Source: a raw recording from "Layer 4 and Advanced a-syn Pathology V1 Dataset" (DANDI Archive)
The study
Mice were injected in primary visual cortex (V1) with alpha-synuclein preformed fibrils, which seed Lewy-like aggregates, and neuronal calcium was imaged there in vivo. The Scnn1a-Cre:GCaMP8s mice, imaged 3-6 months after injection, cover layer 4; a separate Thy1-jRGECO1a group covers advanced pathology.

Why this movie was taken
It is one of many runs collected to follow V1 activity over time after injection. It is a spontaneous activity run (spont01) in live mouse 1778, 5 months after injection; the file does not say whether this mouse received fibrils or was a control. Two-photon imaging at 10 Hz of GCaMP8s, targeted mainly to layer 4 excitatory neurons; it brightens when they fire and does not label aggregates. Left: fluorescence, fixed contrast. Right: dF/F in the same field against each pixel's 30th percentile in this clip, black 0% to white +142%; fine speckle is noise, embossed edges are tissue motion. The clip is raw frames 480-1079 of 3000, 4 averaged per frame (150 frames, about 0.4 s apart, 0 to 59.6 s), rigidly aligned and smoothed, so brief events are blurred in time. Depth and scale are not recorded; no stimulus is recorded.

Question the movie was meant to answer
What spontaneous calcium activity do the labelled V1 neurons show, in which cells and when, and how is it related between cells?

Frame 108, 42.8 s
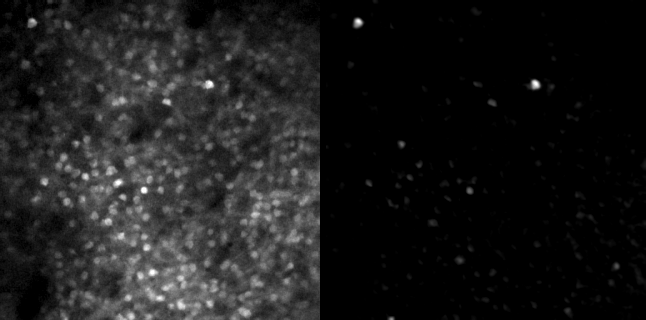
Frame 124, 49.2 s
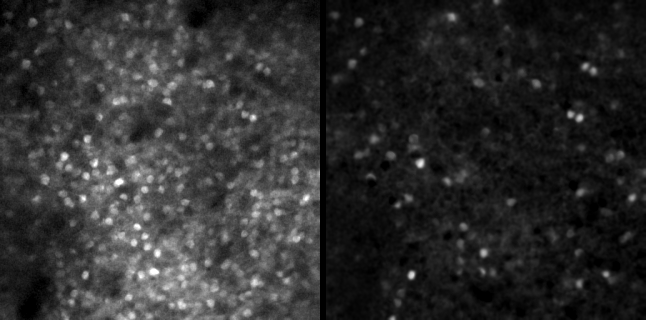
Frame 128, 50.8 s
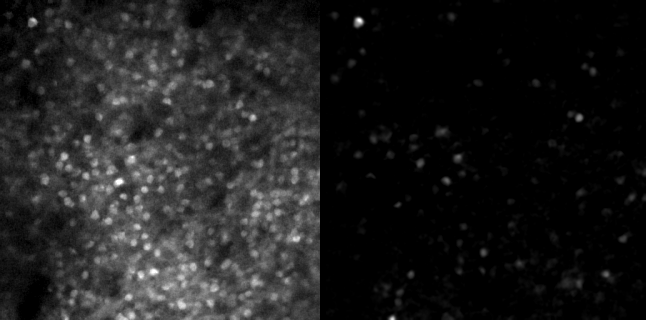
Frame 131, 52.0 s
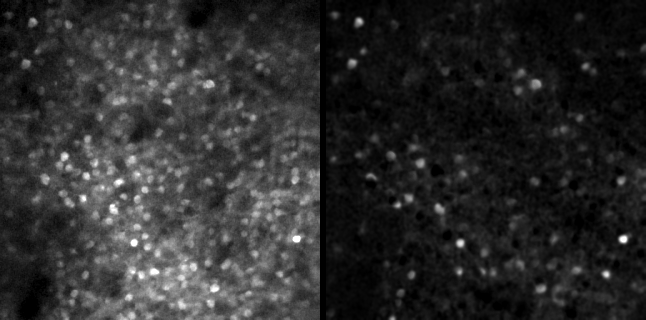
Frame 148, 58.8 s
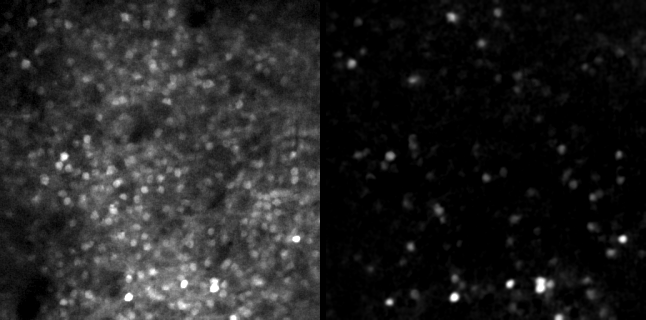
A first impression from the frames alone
Two distant neurons come on near the same time in three successive episodes about 8-9 s apart. Seen: the corner neuron and the upper right-of-centre neuron build up together at about 41.2-42.8 s. Both are prominent again at about 50.8-52.0 s, the corner cell first and the upper cell with its cluster about 1 s later. They then emerge together over 59.2-59.6 s against a general decline. The notes describe each episode but do not link them as apparently the same two cells. Inference: light spread cannot join cells this far apart, so a recurring co-active pair or a shared slow input is possible. Three episodes among hundreds of cells could still be chance, both cells keep residual signal between episodes, and the last is cut off by the clip end.

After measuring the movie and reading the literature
Two distant neurons share one bout, not three
Two visual-cortex neurons far apart in the picture switched on together once, but in the second supposed joint episode they were out of step and the third is a small rise cut off by the end of the clip, so they are not shown to be a repeating pair.

The claim is that two distant V1 neurons come on together in three successive episodes 8-9 s apart. The tests that matter most, the full 3,000-frame run, a matched second session and behaviour, could not be run. Within this clip, 1 of 3 episodes is a clear joint onset.

The cells are the same two throughout, about 187 px apart. The surrounding neuropil does not share their steps and residual shift is at most half a pixel, so the changes are somatic and not scattered light or motion.

In the first episode both leave a quiet baseline at 40.8-41.2 s, climb together and share peaks at 43.6 and 46.4 s. Their correlation is 0.96, matched or exceeded by 0.18% of distant active pairs.

The second episode fails. The corner cell jumps at 50.8 and 53.2 s while the upper cell falls; the upper cell jumps at 52.0 s while the corner cell does not. Half-cell regions and different neuropil corrections agree. The third is a small two-frame rise in both cells, above noise but cut off. Extra peaks remove the 8-9 s spacing.

Is the link more than chance? Evidence points both ways. Counting distant pairs at least this correlated gives 45 including this one, against about 3 in shifted data, and 13 reciprocal-best pairs against about 3. The movie therefore has shared activity, and this pair is probably one example. Yet shifting the corner cell alone gives an equally good partner in 6% of shifts, and between 5.6 and 40 s 12% of distant pairs do as well. Three loose joint onsets occur in 79 distant pairs, against 23-33 by shift. Similar correlated pairs appear in 3 of 4 other movies; the same cells could not be followed.

Best account: ordinary co-activity, with both cells entering one shared bout and then firing largely separately. Shared drive is inferred; its source is untested. A lasting ensemble is not excluded: the two are mutual best partners, share a peak at 57.2 s and keep r 0.67 after removing the mean of other bout cells.

Averaging to 0.4 s blurs onsets and could make near-simultaneous events look simultaneous in the first episode, but cannot create the 1.2 s offsets in the second. Cutting 60 s from 300 s limits repeats and truncates the third. Left-panel clipping slightly flattens the upper cell's peak.

The nearest opened paper reports spontaneous V1 ensembles (PMC8376248), leaving nothing general as new. Treatment is unrecorded, so nothing follows about synuclein.

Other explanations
1. Lasting recurring pair or small ensemble, about 0.12. For: reciprocal best partners, shared peaks at 43.6, 46.4 and 57.2 s, partial r 0.67, excess of strong pairs. Against: opposite-sign steps at 50.8, 52.0 and 53.2 s; r 0.46 over 49.6-59.6 s, matched or exceeded by 21% of distant active pairs.
2. Pure coincidence of independent cells, about 0.11. For: 6% one-cell shift result; strong pairs also arise in shifted sets, 0-9 per set. Against: 45 observed against 3.3; 0.18% rank in episode 1.
3. Motion, focus, neuropil or processing artefact, about 0.02. Against: soma-confined rises, shift at most 0.5 px, opposite-sign steps, no dependence on neuropil factor.
Sub-question within the main explanation: arousal- or movement-linked bout. For: 23 of 300 cells have onsets at 40.4-42.0 s; neutral: 23 also at 50.0-52.4 s. A box at 41-58 s fits 19 cells, but shifted boxes fit 0-29, so that period is not shown to be a special population state. Untested without behaviour.
Fibril-driven hypersynchrony: untestable, as treatment is unknown.

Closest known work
Nearest: PMC8376248 (opened at passages): awake mouse visual cortex layer 2/3; ensembles of co-active neurons in spontaneous activity, pair links tested against circular shifts, some stable and some transient. Same: spontaneous co-activity of V1 cells and the shift test. Differs: layer 2/3, longer recordings, repeated sessions.
PMC8643497 (opened at passages): striatal fibril seeding, somatosensory layer 2/3; pair correlations raised during whisking, not in stationary epochs. Differs: area, layer, seeding site, known treatment.
PMC6737089 (opened at passages): auditory cortex layers 4 and 2/3; heavy-tailed positive pair correlations in ongoing activity, read as shared input or interaction over distances. Differs: area.
PMC4338011 (abstract only): V1 spontaneous pair correlations rise under isoflurane; anaesthesia state is not recorded here.
Left as new: nothing beyond one example pair in layer 4-targeted V1 cells.

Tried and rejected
Event cross-correlation: largest at about 1.2 s in both directions (0.34, 0.42; 0.18 at zero), not one fixed order. Correlation of step changes: r 0.35, exceeded by 4.3% of distant pairs; 0.50 before 40 s (against my reading; few large events there) and 0.10 after 44 s. Early correlation at the 98.7th percentile over 0-40 s fell to the top 12% once the first 5.6 s, with its field-wide brightening, was dropped. Population box at 41-58 s: rejected as special. Same-mouse matching failed, with only rotations within 10 degrees and mirroring tried. My first draft underweighted the 45 against about 3 strong pairs and gave coincidence too much weight; a check corrected this. ROIs are peaks in the rise map, not curated cells; all tests use 150 frames.

